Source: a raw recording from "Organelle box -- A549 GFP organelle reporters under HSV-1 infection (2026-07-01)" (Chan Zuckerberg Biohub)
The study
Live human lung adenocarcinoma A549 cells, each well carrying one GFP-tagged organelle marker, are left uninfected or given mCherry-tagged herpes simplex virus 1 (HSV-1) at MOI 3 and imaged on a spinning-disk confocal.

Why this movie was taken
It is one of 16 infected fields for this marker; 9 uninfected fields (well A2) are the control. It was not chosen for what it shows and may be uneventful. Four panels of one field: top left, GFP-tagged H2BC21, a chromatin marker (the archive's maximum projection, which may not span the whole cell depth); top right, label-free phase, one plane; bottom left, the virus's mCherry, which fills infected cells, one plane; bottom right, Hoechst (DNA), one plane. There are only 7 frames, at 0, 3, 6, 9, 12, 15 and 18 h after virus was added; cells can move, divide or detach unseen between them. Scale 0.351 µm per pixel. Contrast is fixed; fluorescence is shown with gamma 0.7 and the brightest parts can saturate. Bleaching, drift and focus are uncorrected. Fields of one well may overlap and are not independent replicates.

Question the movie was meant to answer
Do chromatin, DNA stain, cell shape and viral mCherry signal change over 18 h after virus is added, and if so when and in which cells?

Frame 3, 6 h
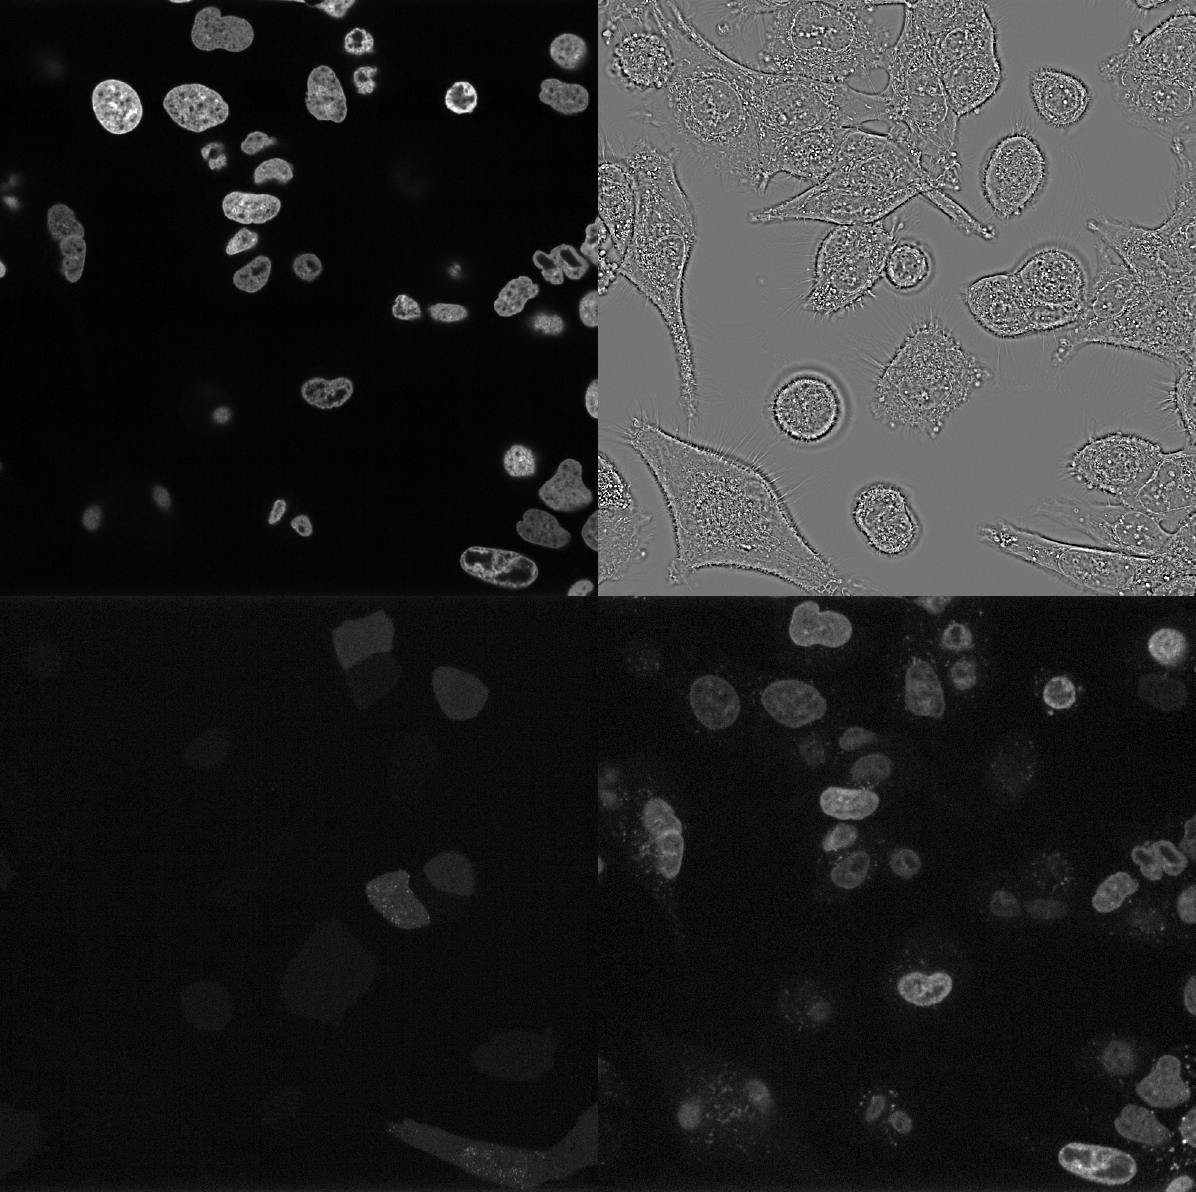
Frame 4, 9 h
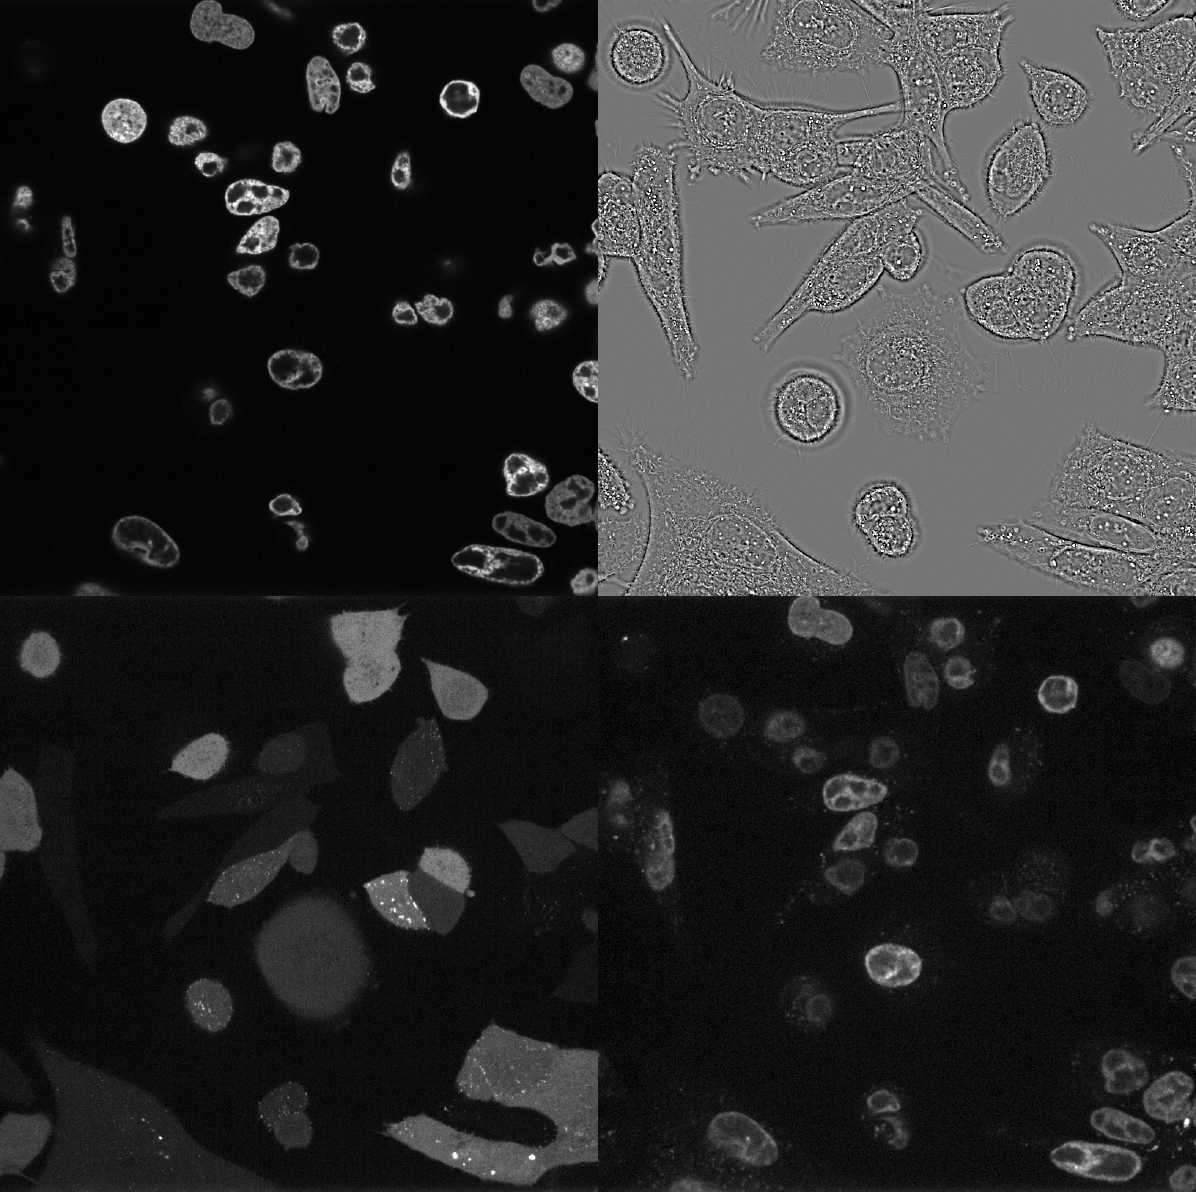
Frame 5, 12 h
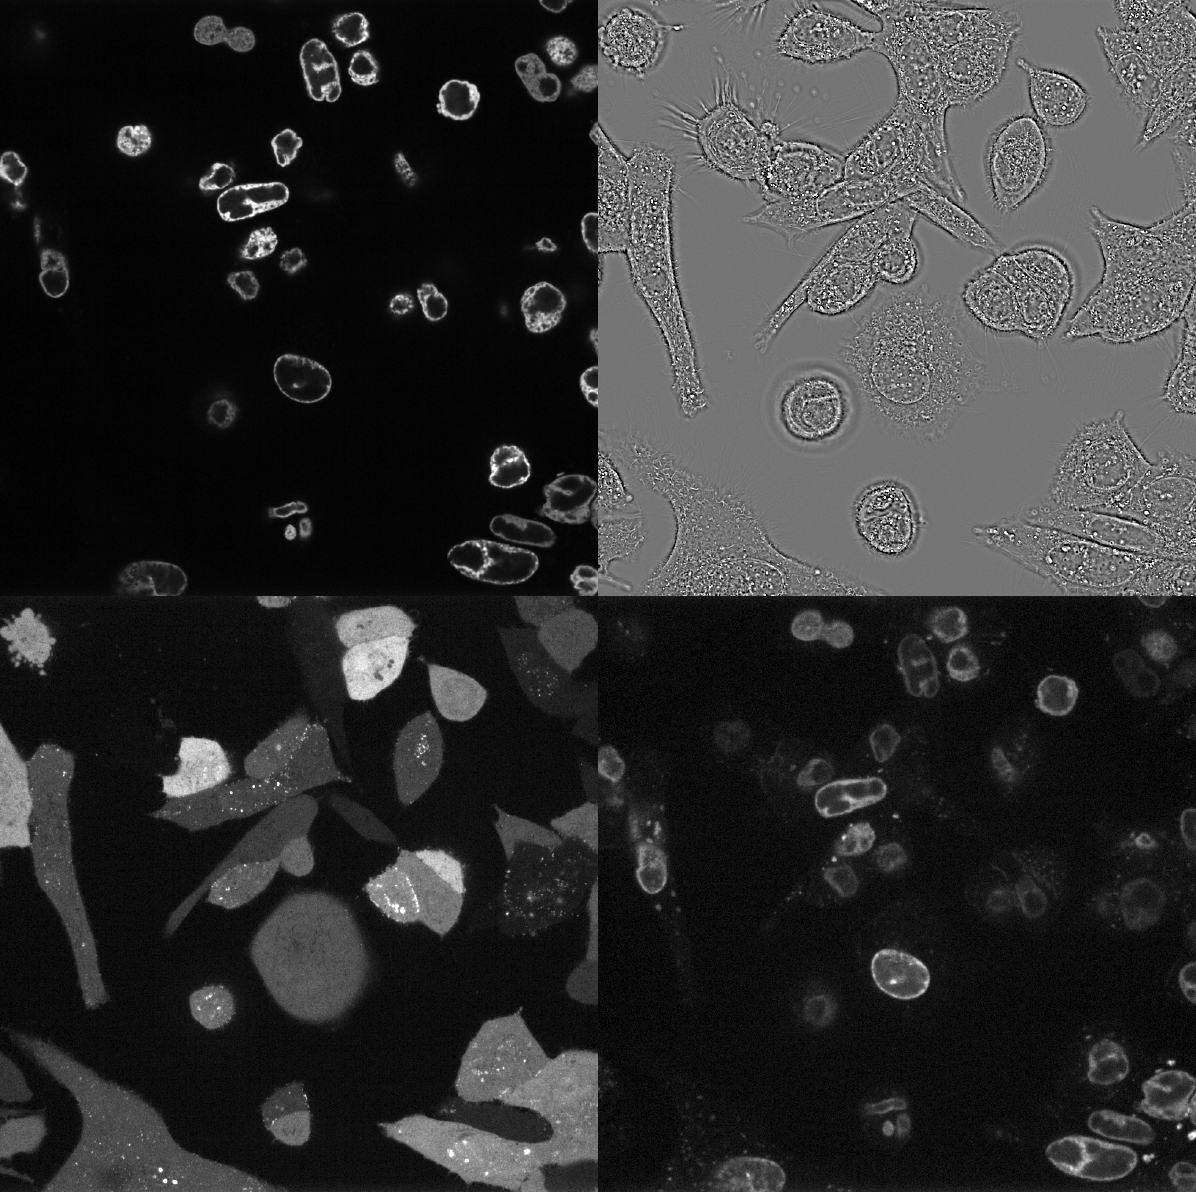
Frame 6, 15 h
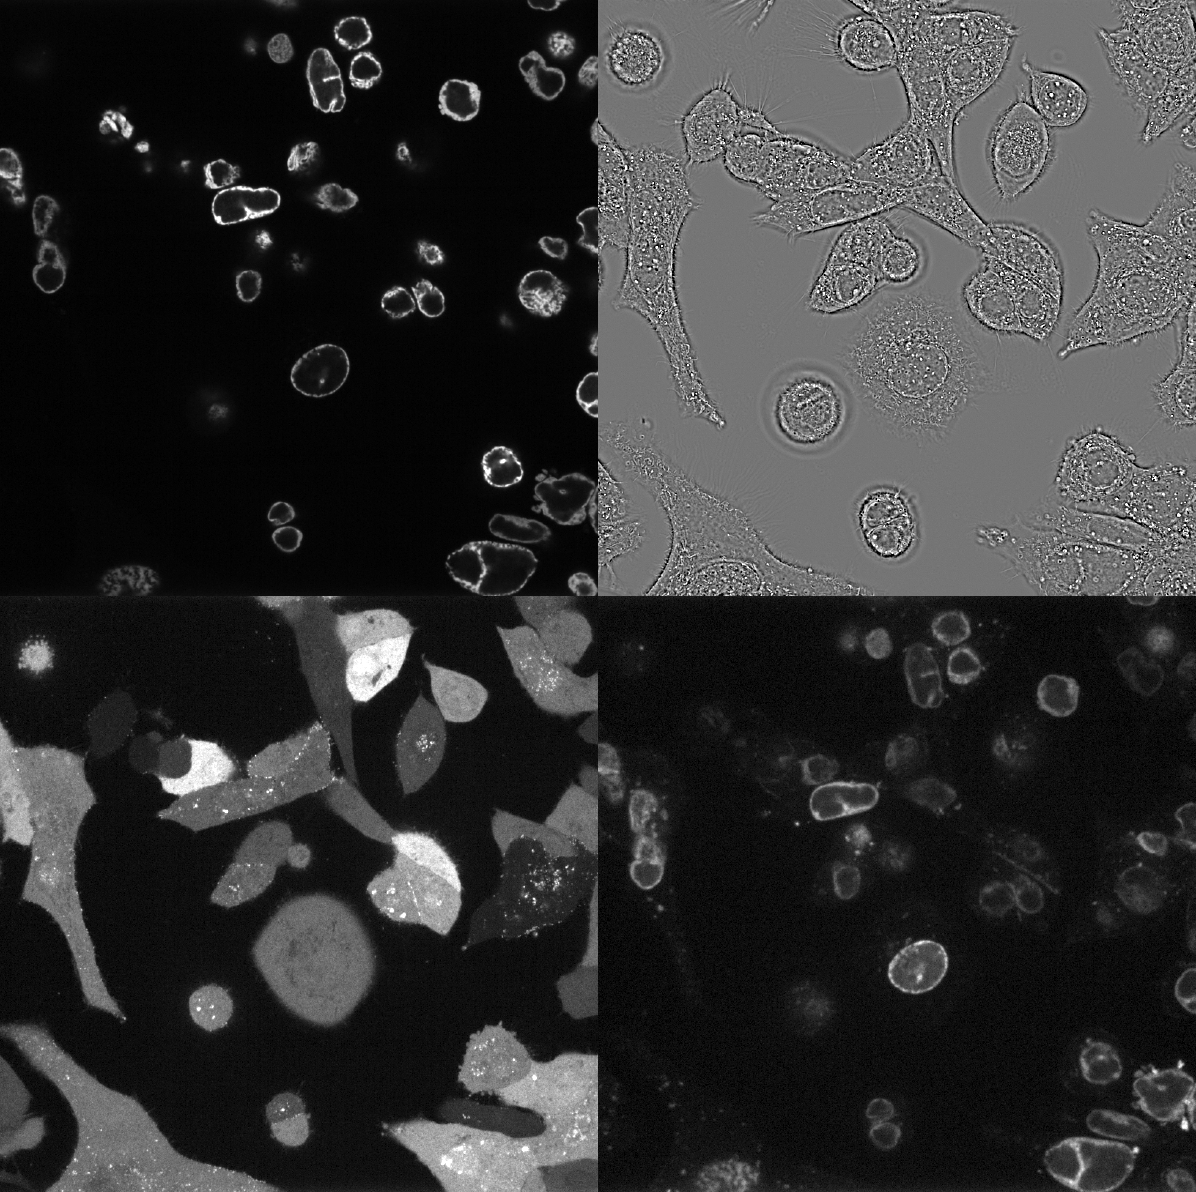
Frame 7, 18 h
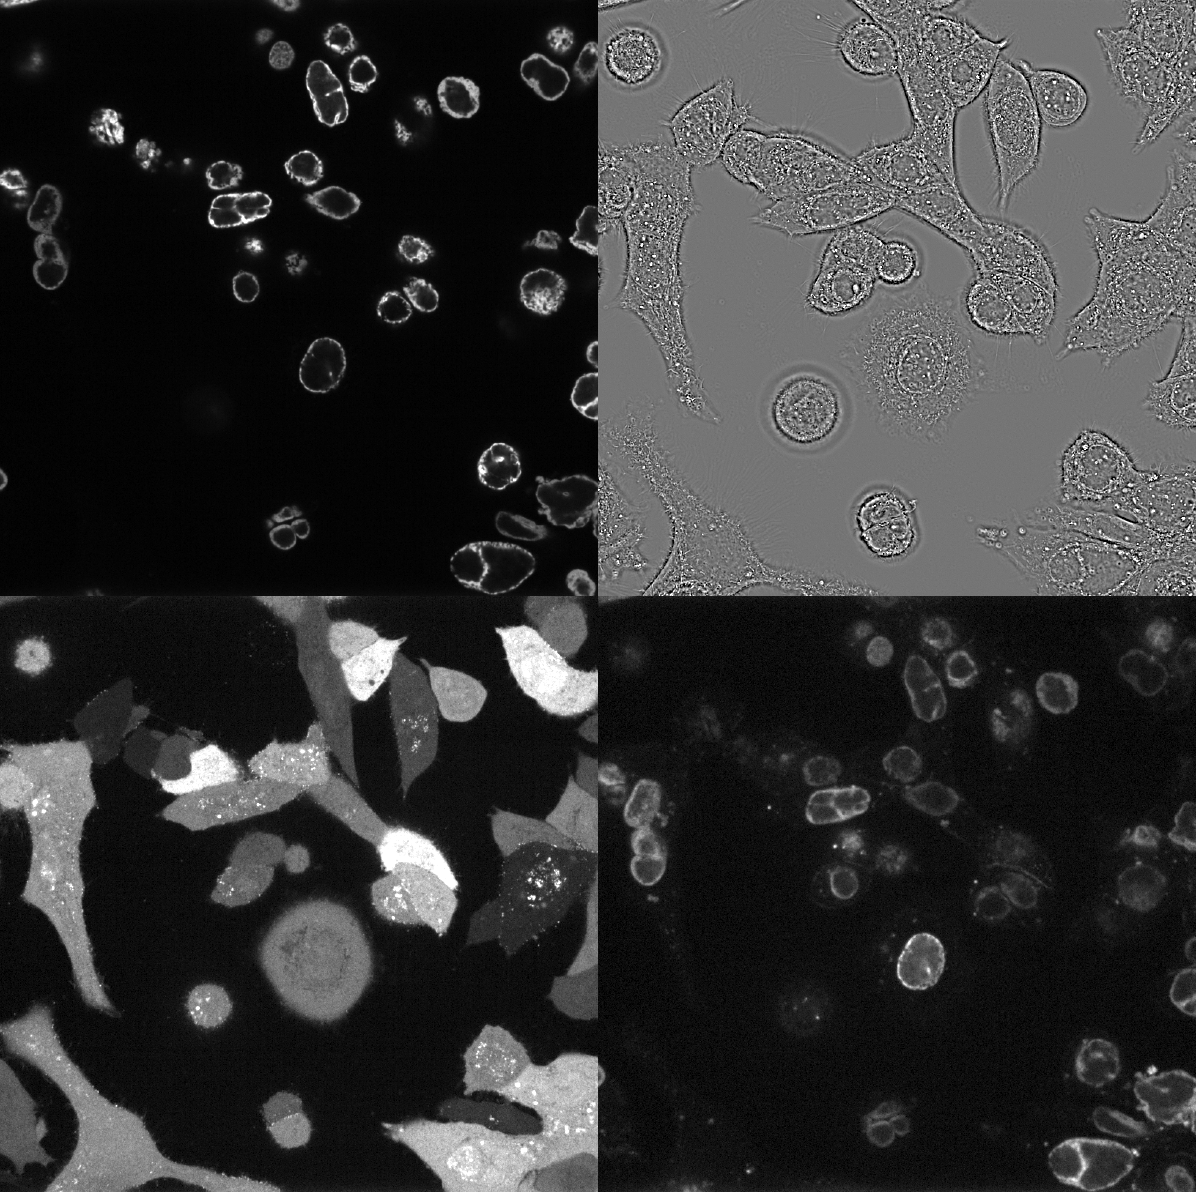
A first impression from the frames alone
Two neighbouring infected cells reach the same mCherry level while the puncta-lined border between them fades: possible local cell fusion. At 9 h the cluster shows three clearly different mCherry levels, with the left cell bright and full of puncta and the lower-right cell dim. By 12 h these two look nearly equal, on either side of a line of puncta along their contact. By 15-18 h the line is only a remnant and they read as one body, while the border with the upper, much brighter cell stays sharp. HSV-1 glycoproteins can fuse cells, though many strains do so little in culture. Fusion or a cytoplasmic bridge could even out a soluble reporter. The lower cell catching up by itself, or one cell sliding over the other, would look similar at 3 h sampling in one plane.

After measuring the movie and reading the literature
Neighbouring infected cells cross in brightness, not fuse
Two touching herpes-infected cells looked as if they merged because the later one caught up in red signal, but it then overtook its neighbour with a border still visible, so they most likely stayed separate.

HSV-1 can make cells fuse, and a fused pair should share a soluble reporter. The first reader saw two neighbours of unequal mCherry brightness come to match while the bright line between them faded.

What cannot be tested comes first: there is no membrane marker, no photobleaching, one plane and 3 h sampling, so an intact membrane is inferred. Also, at 15 h the step across the contact (+14) is smaller than variation inside the cells (up to 20), so mCherry alone shows no border at that frame. The puncta line really does weaken, from 97% to 43% of its length standing out between 12 and 18 h.

The approach to equality is nevertheless a crossing. With gamma undone, the left cell reads 64, 105, 114 and 121 at 9, 12, 15 and 18 h; the right reads 21, 80, 138 and 163. The local step is -28 at 12 h and +44 at 18 h, against in-cell maxima of 11 and 19. A lasting shared cytoplasm should not hold that later step. The left cell never loses signal. By eye, phase shows a line between the cells from 9 to 18 h with a nucleus on each side.

The right cell needs no donor: its gain of about 58 units per 3 h is within that of three cells measured elsewhere in the well. In field B_2_0 one of two pairs examined does the same, from equal at 12 h (89/89) to 103/208 at 18 h, with a phase border and separate nuclei. The second, with its own puncta line, is still near equal at 18 h and decides nothing. Over four fields of this one well, 29 of 36 hand-picked touching pairs differ at least 1.2-fold at 18 h; 7 do not, and with small boxes the pair in question is among the 7 (133/155, left box near puncta). Pairs were chosen where a border could be seen, so this shows that unequal neighbours are common, not how rare fusion is.

mCherry is a single plane, so projection did not create the pattern; overlap of cells could blur the contact, and gamma makes 114 and 138 look alike by eye. H2B is a maximum projection, so nuclei in it could overlap.

The best explanation is asynchronous infection. More than 3 h of spread in onset is published for mCherry HSV-1 (PMC5671993), virus gathering at contacts is published (PMC10883806), and fusion is described as rare in HSV-1 infections (PMC5962101). The record names no strain. A brief or narrow opening is not excluded, and the puncta are unidentified. Nothing new remains beyond the example itself.

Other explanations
1. Full, lasting fusion by 15-18 h. For: near-equal levels, no mCherry step beyond noise at 15 h, line fading. Against: 18 h step 44-46 vs in-cell maximum 19, phase line, left cell does not lose signal. About 2%.
2. Narrow or transient bridge with slow leakage. For: cannot be excluded at 3 h sampling; the 15 h data fit it. Against: right cell rises no faster than cells elsewhere and overtakes the presumed donor. About 4%.
3. One cell sliding over the other in the single plane as main cause. For: cells change shape, border moves. Against: levels across both cells change and nuclei stay side by side. About 4%.
4. Display. Gamma makes 114 vs 138 look equal by eye; it contributes to the impression of merging but not to the linearised trend.

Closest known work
Nearest: PMC5671993 (passages read): mCherry HSV-1 in Vero; onset differs by more than 3 h between cells at MOI 5. Same: asynchronous reporter rise. Differs: Vero, NLS-tagged mCherry, no touching pairs analysed. Left as new here: only the example of a touching A549 pair crossing in level, which is not a new finding.
PMC10883806 (passages read): HSV-1 particles accumulate at cell-cell contacts. Same: a puncta line on contacts. Differs: tagged virions; puncta here are unidentified.
PMC5962101 (passages read): cell fusion rarely occurs in HSV-1 infections; wild type forms syncytia with salubrinal. Differs: Vero, ZO-1 stain, drug or syn mutants.
PMC10374626 (passages read): heterogeneous HSV-1 protein levels between HeLa cells, fixed samples.
PMC7948757 (passages read): varied infection stage at each time, HFF, dual reporter.
PMC10892784 (abstract only): hyperfusogenic gB.

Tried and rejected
Free-position step fit was captured by puncta at 12-18 h; replaced by masked windows and a null using lines inside both cells. Automatic nuclear count failed where nuclei touch. The 'large round' isolated-cell box gave background-like values and was discarded. Of 40 hand-picked pairs, 4 were dropped: 2 with a box on or near background, 2 with background between the boxes. Pairs were picked mostly because a border or level difference could be seen, so 29 of 36 is biased upward and is not a fusion rate; no known fused pair was available as positive control. Searches found no A549-specific HSV-1 fusion report.

